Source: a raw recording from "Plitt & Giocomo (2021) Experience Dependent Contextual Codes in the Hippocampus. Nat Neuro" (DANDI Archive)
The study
Head-fixed mice run virtual linear tracks whose appearance can be blended between two extremes (morph 0 and 1) during imaging of hippocampal CA1. Groups differ in which morphs they trained on; the study asks how prior experience shapes the way CA1 represents position and context.

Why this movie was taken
It is one excerpt of many sessions, not chosen for its content, so it may be uneventful. Awake female CaMKII-cre mouse F5, frequent morph group (all morphs equally often). Two-photon imaging of the pyramidal cell layer through a cannula; excitatory neurons express viral GCaMP6f, brighter as calcium rises with firing. Left: fluorescence. Right: same field, rise above each pixel's clip median divided by local noise; active cells are bright spots, fine speckle is noise. 140 frames, 0-44.95 s, about 0.32 s apart, each averaging 5 raw frames, then smoothed over neighbouring frames; brief events are blurred and steady activity is suppressed at right. Rigidly aligned; no bleaching correction; scale not recorded. Lap 108 (morph 1) ends 0.6 s; lap 109 (morph 1) 2.8-18.3 s; lap 110 (morph 0.5) 22.0-34.3 s; no lap listed afterwards. Reward 12.3 s; licking 10.3-14.7 and 28.7-31.1 s. Slowest running about 12-14 s.

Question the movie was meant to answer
Which cells in the field are active, and when, relative to track position, morph, running and reward?

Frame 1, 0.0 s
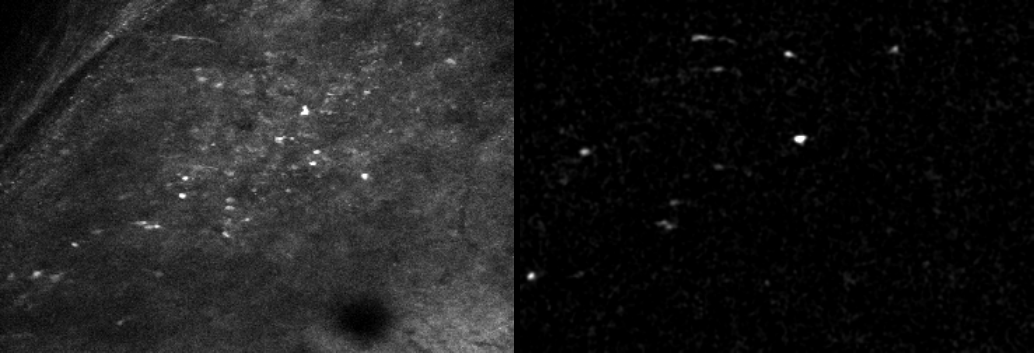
This is the pyramidal cell layer of hippocampal CA1 in a mouse running a virtual track. Its excitatory neurons receive input from CA3 and entorhinal cortex, and in other work many act as place cells, firing in bursts at particular positions. Spikes open voltage-gated calcium channels, and the calcium entering binds GCaMP6f, which brightens within a fraction of a second and fades over roughly a second, so each signal outlasts its burst. Blending the track's appearance tests whether these cells keep one map or switch to another, given that this mouse met all morphs equally often.

The mouse is now finishing lap 108 (morph 1), and CA1 is in a sparse state: only a handful of compact, soma-sized cells rise above their own baselines, the strongest near mid-field and another at the left edge. A thin, elongated signal near the top is probably a neurite. Several of the brightest cells in raw fluorescence are silent in the activity map, so their brightness is steady, perhaps from high expression or high resting calcium, and not a new response. The active cells may be coding the track's end, but calcium lingers and one moment cannot separate position from running; repetition on lap 109 would help.

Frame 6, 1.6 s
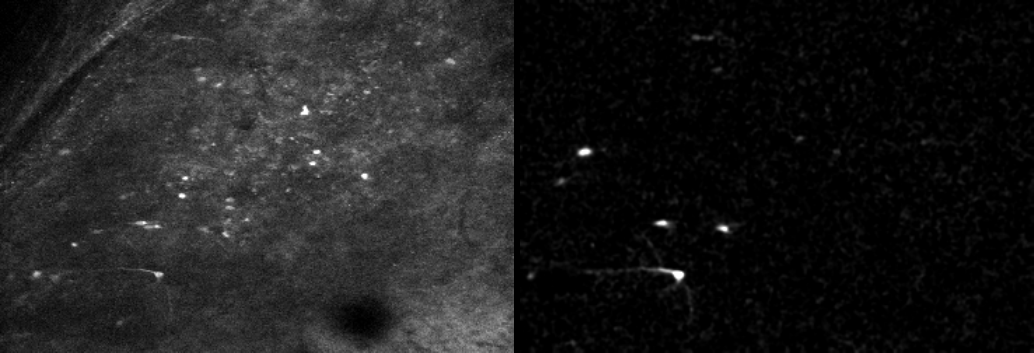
CA1 hands most of its activity from one small group of cells to another as lap 108 ends and the mouse enters the gap before lap 109. The mid-field cell fades to a trace by 1.6 s, as expected when firing stops and calcium is pumped out. The left-edge cell falls to about half its starting level but stays lit, so it probably kept firing at a lower rate. A cell on the left, already weakly active, strengthens from 0.6 s, and two cells lower down follow by 1.3 s. This staggered sequence would fit successive place fields or a response to the lap's end, but one pass cannot separate them.

The most striking newcomer lights its soma faintly at 1.0 s and by 1.6 s its branching processes too, probably dendrites lying in the imaging plane. A strong burst probably sent back-propagating spikes into them, opening calcium channels there. Those spikes travel in milliseconds, so the later appearance of the dendrites reflects accumulating calcium and detection limits, not slow spread.

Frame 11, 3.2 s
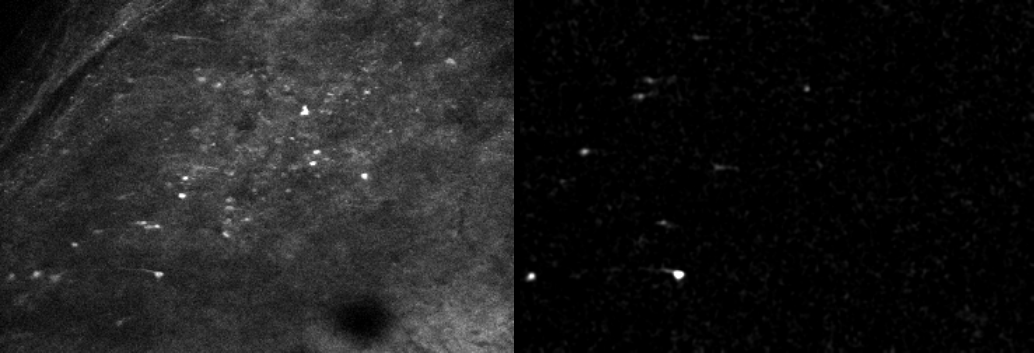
CA1 lets most of the between-lap group fall quiet as lap 109 (morph 1) begins at 2.8 s, while other cells start or resume firing. The fading cells do not switch off together: the right-hand member of the lower pair is nearly gone by 2.6 s, while its partner and the upper-left cell are still faintly visible at 3.2 s. The slower ones probably fired longer or began with more calcium to clear.

In the branching neuron, the processes peak near 1.9 s and then retreat toward a still-bright soma: by 2.9 s the main process has lost most of its peak signal while the soma keeps about 80%. Thin dendrites have much membrane for their volume, so pumps can empty them quickly; later spikes may also have reached them less well.

The left-edge cell that was active as lap 108 ended brightens again from 2.3 to 3.2 s, so one cell fires on both sides of the gap. Several weak signals join higher up by 3.2 s. The track's end and start, its reappearance or running could drive this; lap 110 offers a comparison, with a changed morph.

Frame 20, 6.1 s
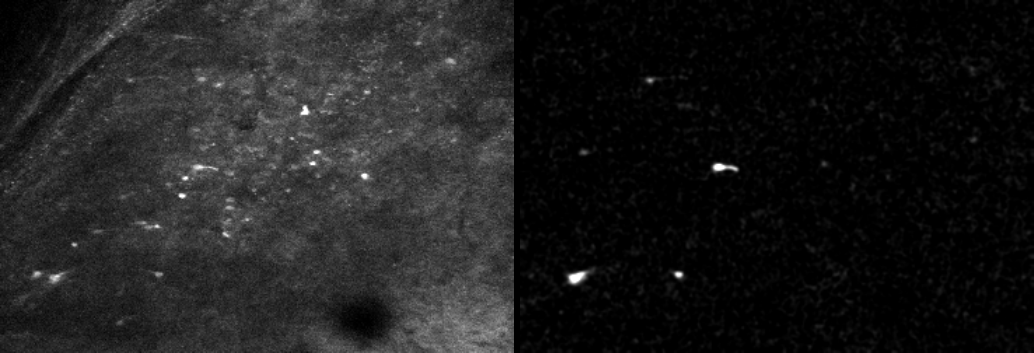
CA1 passes activity through a new sequence of cells as the mouse runs the early part of lap 109. The lower-left edge cell, which fired at the lap's start, dims from 3.9 s and is gone by 6.1 s. A mid-field neuron takes over, faint at 3.2 s and strong by 4.2 s, then weakening slightly. A cell near the silenced edge cell follows in two steps, weak from about 4 s and then surging by 5.8 s, probably as sparse spikes give way to a burst. This order fits successive place fields, and the second step could be the mouse entering a field's centre; elapsed time or running could also explain it. Activity jumps across the field and back, as expected if neighbouring cells need not code neighbouring places.

In the mid-field neuron, soma and attached process brighten together, probably by back-propagating spikes. The branching neuron's soma is still lit at 6.1 s, longer than indicator decay readily explains, so it probably kept firing after its first burst.

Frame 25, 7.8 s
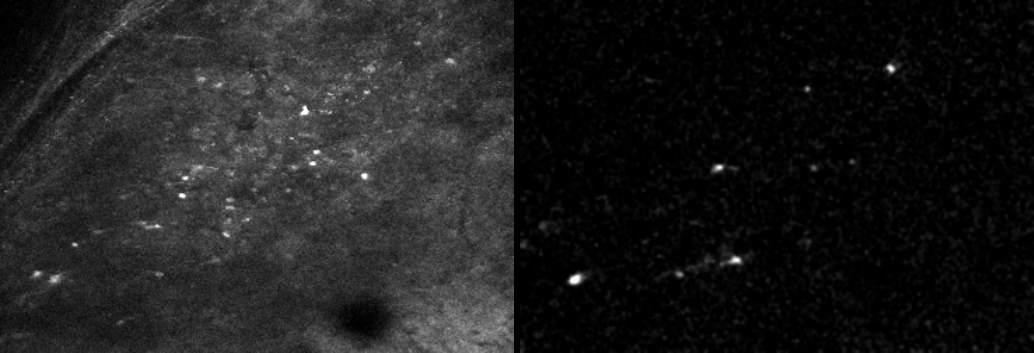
CA1 hands over again as the mouse passes the middle of the lap 109 track (about 250 cm by 7.8 s; morph 1), with the earlier cells winding down as new ones start. The mid-field neuron dims steadily from 6.1 to 7.8 s, its process faster than its soma, as in the branching neuron. This slow taper suggests that firing thinned out before stopping, as when a mouse leaves a place field. The lower-left cell stays strong to about 7.1 s, with its short process lit, then begins to shrink, so its surge was probably sustained firing and not one brief burst; its centre shifts slightly, so two touching cells firing in turn could also prolong it.

Two upper-right cells follow, one clear by 7.4 s and a stronger one by 7.8 s. By 7.8 s another neuron, lower down, lights its soma and a long, patchy process together. This is probably a dendrite invaded by back-propagating spikes. Its gaps probably mark where it leaves the imaging plane, while one bright point along it is the branching neuron's fading soma. The near-simultaneous newcomers may share a stretch of track, but need lap 110 for comparison.

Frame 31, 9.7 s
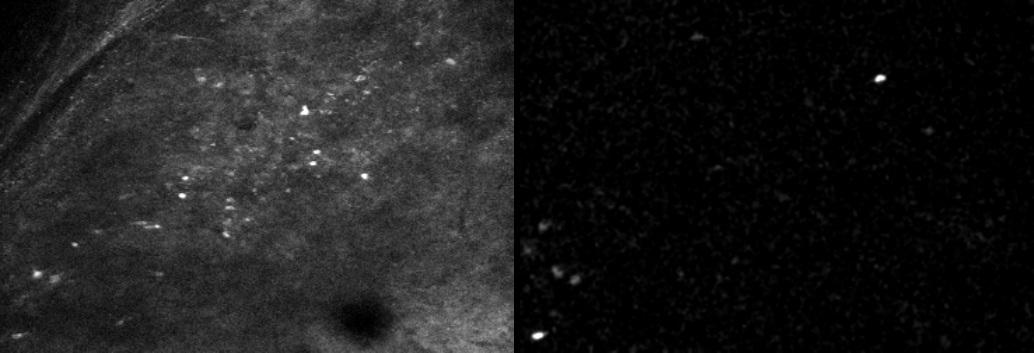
CA1 turns over nearly all its active cells as the mouse slows and reaches about 290 cm on lap 109. The neuron with the long dendrite peaks at 8.1 s, loses its process by 8.4 s and leaves only a faint soma by 9.4 s. That decay of about a second fits one burst followed by calcium clearance. The stronger upper-right cell vanishes even sooner, probably after fewer spikes, whereas the lower-left cell continues its slow decline to 8.4 s and then fades faster, as expected if thinning firing finally stopped.

A cell in the lower-left corner takes over from 8.4 s and stays bright, while one at the left edge fires weakly and fades. An upper-right neuron rises from 9.1 to 9.7 s, right beside the one that fell silent by 8.7 s. These close neighbours firing at different times fit CA1's intermixed place fields (PMC12933062). The newcomers start before licking (10.3 s) and reward (12.3 s), so neither triggered them; position, slowing or anticipation could.

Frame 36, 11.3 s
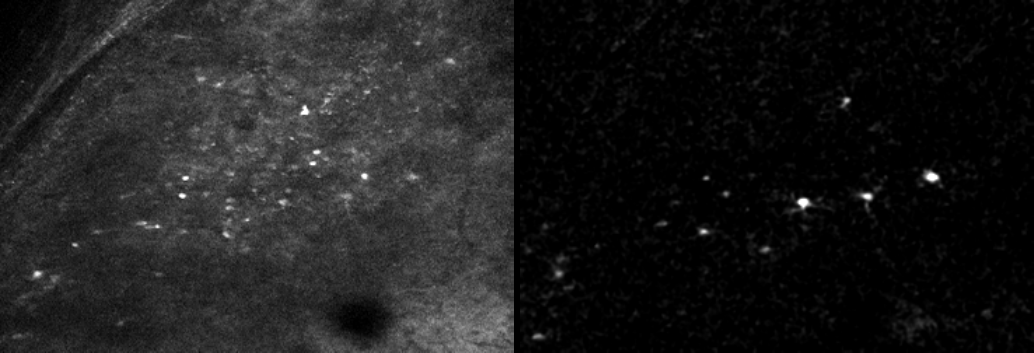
CA1 recruits a larger, more synchronous group of cells as the mouse starts licking on lap 109, about a second before reward. The upper-right neuron fades from 10.3 s and is gone by 10.7 s, while the lower-left corner cell declines more slowly. A right-hand neuron and a smaller one left of centre appear at 10.3 s; the small cell is faint again by 11.3 s, but the right-hand one stays bright, probably through continued firing.

Between 11.0 and 11.3 s, two neurons near mid-field surge together, lighting somata and short dendrites, probably through back-propagating bursts, and weaker cells join them. Shared place fields near the reward site could explain this grouping, as could anticipation, licking or slowing. Reward itself cannot, because it comes at 12.3 s. Synchrony during a sharp-wave ripple is possible if the mouse pauses, but calcium signals this slow cannot show it. Diffuse flicker at lower right looks more like slight tissue movement than cell firing.

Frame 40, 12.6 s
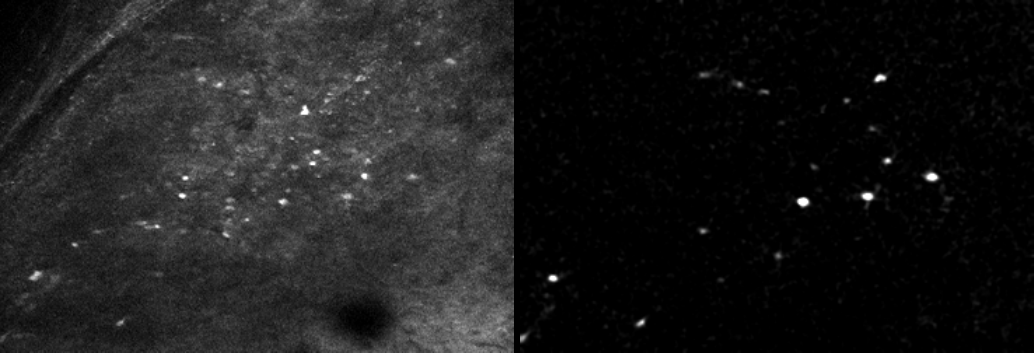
CA1 shifts from a pre-reward group to another, nearly synchronous one around reward delivery at 12.3 s, as the mouse slows to about 2 cm/s and keeps licking. The upper neuron and a smaller cell left of mid-field peak at 11.6-12.0 s and are faint by 12.6 s, probably after brief bursts. The left of the mid-field pair loses its dendritic signal by 12.3 s while its soma stays bright, as in the branching neuron; the right-hand neuron also persists, so continued firing near the reward site is likely.

At 12.3 s an upper-right cell and a lower-left cell begin to appear; by 12.6 s both are strong, joined by a second lower-left cell, one above the mid-field pair and a row of weak signals at the top. The upper-right cell is the one that fired at 9.1-10.0 s, before licking, so reward cannot be its only drive. For the others reward is a possible trigger, and reward-related cells are known in CA1 (PMC12229899), but position, slowing or ripple synchrony could act too, and temporal smoothing blurs which came first. Lap 110, with licking but no listed reward, offers a partial test.

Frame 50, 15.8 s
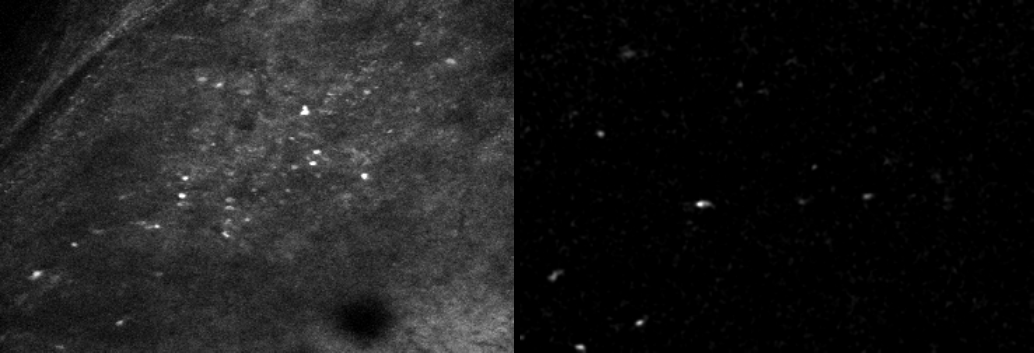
CA1 lets most of the reward-time group fall quiet as the mouse goes from its slowest running back toward faster movement, then recruits a few new cells. The right-hand neuron and the mid-field pair dim between 12.6 and 13.6 s. The cell above the left member of that pair does the opposite, rising by 13.3 s and fading by 14.2 s. This staggering argues against a single ripple driving the whole group.

The two lower-left cells stay lit beyond the end of licking (14.7 s), longer than one brief burst readily explains, so they probably kept firing after reward. The upper-right and right mid-field cells partly recover at 14.9-15.2 s, perhaps through renewed spikes, though slight tissue movement could have dimmed them at 14.2 s.

A left-hand cell appears by 14.9 s. By 15.8 s a neuron left of centre lights its soma and a short process, and another fires at the lower edge. Post-reward positions or renewed running could recruit them.

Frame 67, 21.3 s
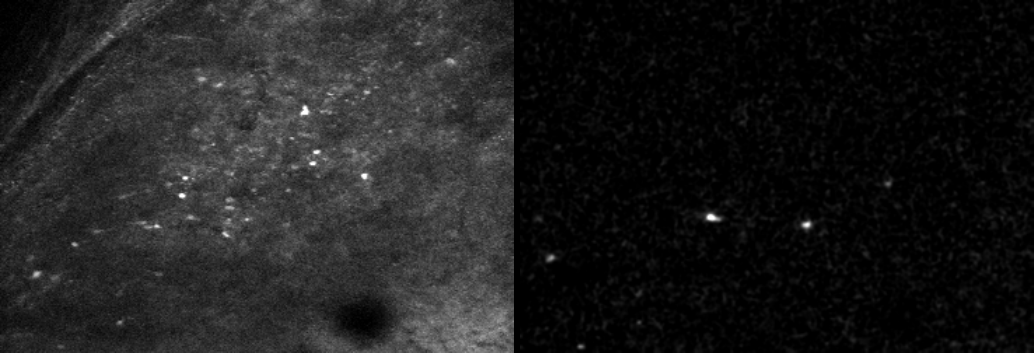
CA1 thins to two or three active cells over the last stretch of lap 109, from about 16.8 s, while the mouse speeds up to roughly 56 cm/s. It stays this sparse into the gap after 18.3 s, then recruits a small new group shortly before lap 110. The neuron left of centre is nearly undetectable by 16.8 s, as expected after one short burst. A cell right of mid-field takes over at 17.8-18.8 s and is gone by 19.4 s; it could code the track's end. The left-edge cell, active as lap 108 ended, lights weakly again just after this lap's end (18.4-19.7 s).

The two lower-left reward-time cells now part ways. One fades by 17.8 s, while the other re-brightens then and is still faint at 20.4 s, far longer than indicator decay, so it probably fired again. Its activity across reward, running and gap argues against a narrow place field. The lower-edge cell also returns, peaking at 20.4 s, though movement at the image border could contribute.

By 21.3 s, two strong cells and a weaker left-hand one appear before lap 110 begins. Its track cannot have triggered them unless visible early; elapsed time, running or anticipation might.

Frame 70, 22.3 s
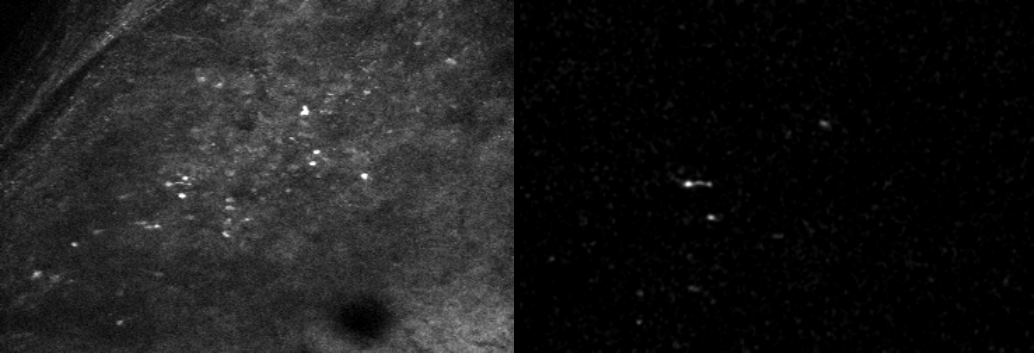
CA1 lets its between-lap group wind down as lap 110 (morph 0.5) begins at 22.0 s, much as it did before lap 109, and a different neuron starts to fire. The strong cell right of mid-field weakens from 21.7 s and is gone by 22.3 s. Its left-hand partner stays bright until 22.0 s and then drops, so it probably kept firing longer. The weak left-hand and right-hand cells fade too.

A neuron above the left-hand partner is faint at 22.0 s and bright by 22.3 s, together with a beaded process and visibly in raw fluorescence as well. The joint rise suggests one cell with back-propagating spikes entering an in-plane dendrite, though the bead at the far end could be a second cell. It could respond to the track's appearance or its start, but smoothing blurs whether it began just before. An upper cell also appears faintly by 22.3 s. This is too early to tell whether morph 0.5 reuses lap 109's sequence.

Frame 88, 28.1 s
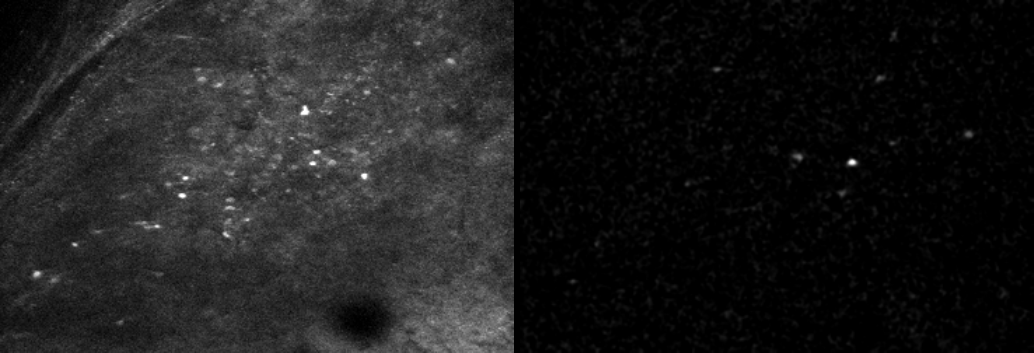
CA1 opens lap 110 (morph 0.5) with a burst across several neurons, then passes activity through a sparser sequence as the mouse runs past mid-track (about 270 cm by 28.1 s). By 23.3 s an upper-left neuron lights its soma and process, a long thin neurite appears below it, and a mid-field cell fires. The mid-field cell is gone by 24.3 s and the neurite nearly so, probably after brief bursts. The upper-left neuron, weakly active over a similar stretch of lap 109, and the start-of-lap neuron last until about 27 s, so both probably kept firing. In the latter, the far bead dims with the process while the soma stays bright, favouring one cell over two.

An upper-right cell (24.3 s), a lower-left pair (25.2 s), a curved upper-right neuron (27.2 s) and a cell right of mid-field (28.1 s) follow, as expected of successive place fields. The longer-lasting lower-left cell peaks near 190 cm, close to where a lower-left cell peaked on lap 109 (about 205 cm). The map may be partly kept, but the outlines overlap imperfectly, so these could be touching neighbours. The cell right of mid-field instead fired at the end of lap 109, so its timing on the track differs. It rises before licking (28.7 s), so licking did not trigger it.

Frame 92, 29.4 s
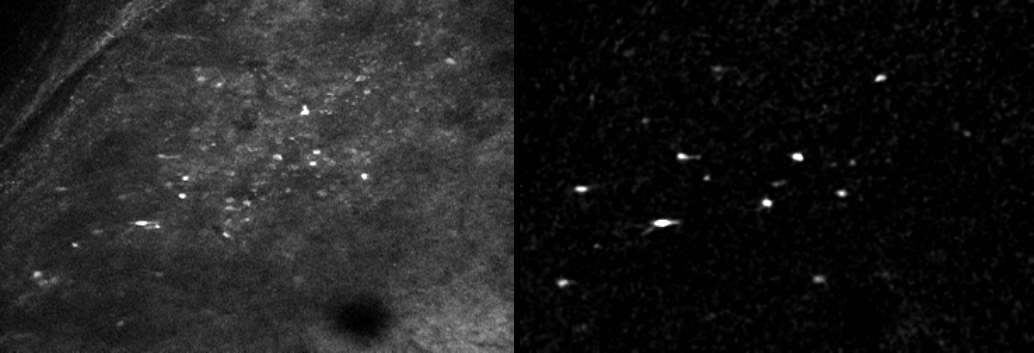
CA1 again recruits a larger, tightly grouped set of cells as licking begins, this time on lap 110 (morph 0.5), and in two waves. A mid-field neuron and an upper-right one, both faint at 28.1 s, are bright by 28.5 s, just before licking (28.7 s). The cell right of mid-field peaks with them and fades over the next second. Licking is therefore unlikely to have triggered the first wave; position or anticipation could have. The upper-right neuron fired at about 290 cm on lap 109 and now fires from about 280 cm, so its response to this place survives the morph change.

The second wave follows mostly on the left: a neuron left of centre appears at 28.8 s and becomes the strongest by 29.4 s, also in raw fluorescence, joined by several others. The strongest neuron was only weakly lit after lap 109's lick onset, and most of the others were not clearly lit then. The approach or licking state thus recruits a similarly large group, but largely different cells. No reward is listed for this lap, which weakens reward delivery as the cause.

Several left-hand neurons show processes running in roughly the same direction, probably dendrites of aligned pyramidal cells lying in the imaging plane.

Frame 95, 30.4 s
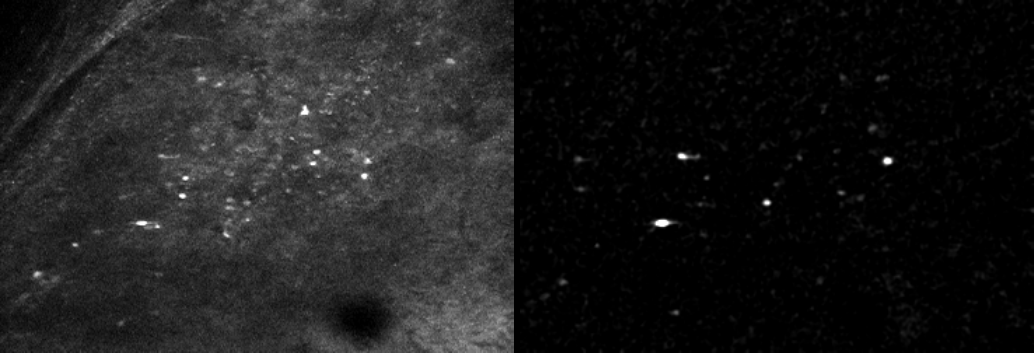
CA1 narrows its lick-onset group to a few persistent cells, although the mouse keeps licking until 31.1 s on lap 110 (morph 0.5). The first-wave mid-field neuron dims steadily and is barely visible by 30.4 s. Its upper-right partner holds until 29.8 s, then falls almost to background, so it probably fired slightly longer. Several second-wave cells on the left and below also fade. Because these cells decline during ongoing licking, licking alone is unlikely to sustain their firing; the mouse leaving their place fields, or fading reward expectation, could explain it.

The strongest neuron left of centre, one above it and a mid-field cell stay lit, probably through continued spikes. In the strongest neuron, the slanting process retreats while the soma remains bright, as in earlier neurons whose firing eased.

A right-hand neuron emerges at 29.8 s and is strong by 30.1 s, also in raw fluorescence, at about 305 cm. The same cell, above the mid-field pair, lit on lap 109 at about 322 cm just after reward. Its return without a listed reward fits position or the licking state better than a response to the missing outcome.

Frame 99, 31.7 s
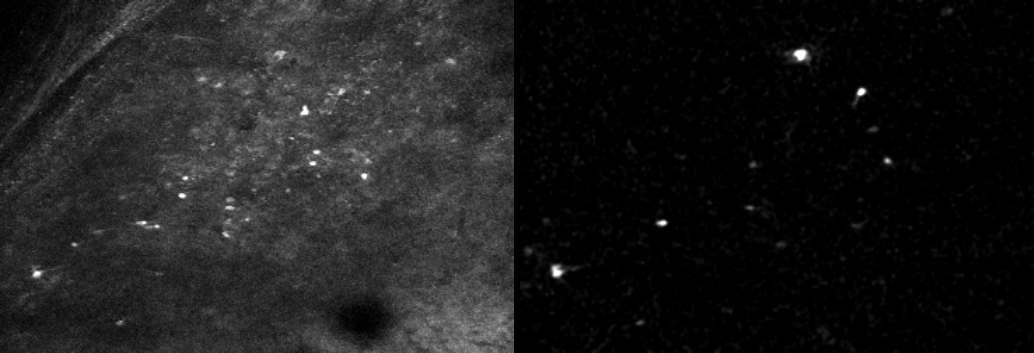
CA1 replaces its licking-time group with a new set of strongly firing cells as licking ends (31.1 s) and lap 110 (morph 0.5) continues. The mid-field cell is nearly gone by 31.0 s, and the neuron above the strongest left-hand cell fades by 31.4 s. The strongest cell itself shrinks more slowly, as if its firing were thinning out. The right-hand neuron stays bright to 31.4 s and then drops, so its strong activity lasted under two seconds and did not track the lick bout.

The newcomers start in sequence: a lower-left neuron and an upper-right one are faint at 31.0 s, and a top neuron follows at 31.4 s. The top neuron then surges by 31.7 s, also in raw fluorescence, probably through an intense burst; its faint halo could be nearby dendrites or out-of-focus light. The other two light short processes, probably dendrites invaded by spikes. A lower-left signal at nearly the same site was lit after reward on lap 109, peaking near 360 cm; it is now strong near 350 cm. If it is one cell, position explains it better than reward. The other newcomers could follow later positions, renewed running or the end of licking.

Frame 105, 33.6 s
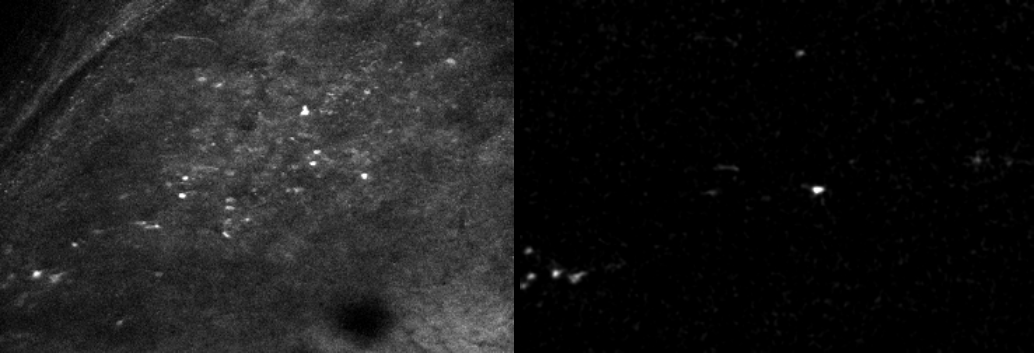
CA1 lets its post-licking group wind down and recruits a new set as the mouse nears the end of lap 110 (morph 0.5). The upper-right neuron dims from 32.3 s and is gone by 33.0 s. The top neuron loses its halo by 32.3 s, then its soma fades gradually to a trace at 33.6 s, as expected when an intense burst leaves more calcium to clear. The lower-left neuron loses its process but keeps a weak soma.

From 33.0 s, cells at the left edge and a neighbour of the lower-left neuron light up. A mid-field neuron, barely detectable then, is strong with a short process by 33.6 s, probably through a burst. Faint thin neurites appear too, though slight focus movement could reveal them.

One left-edge cell is the one lit as lap 108 (morph 1) ended and again just after lap 109 (morph 1) ended, so an end-of-track response seems to survive the morph change. The mid-field neuron is not the one active at the end of lap 108; it lies at a different site, so the end-of-track group only partly repeats.

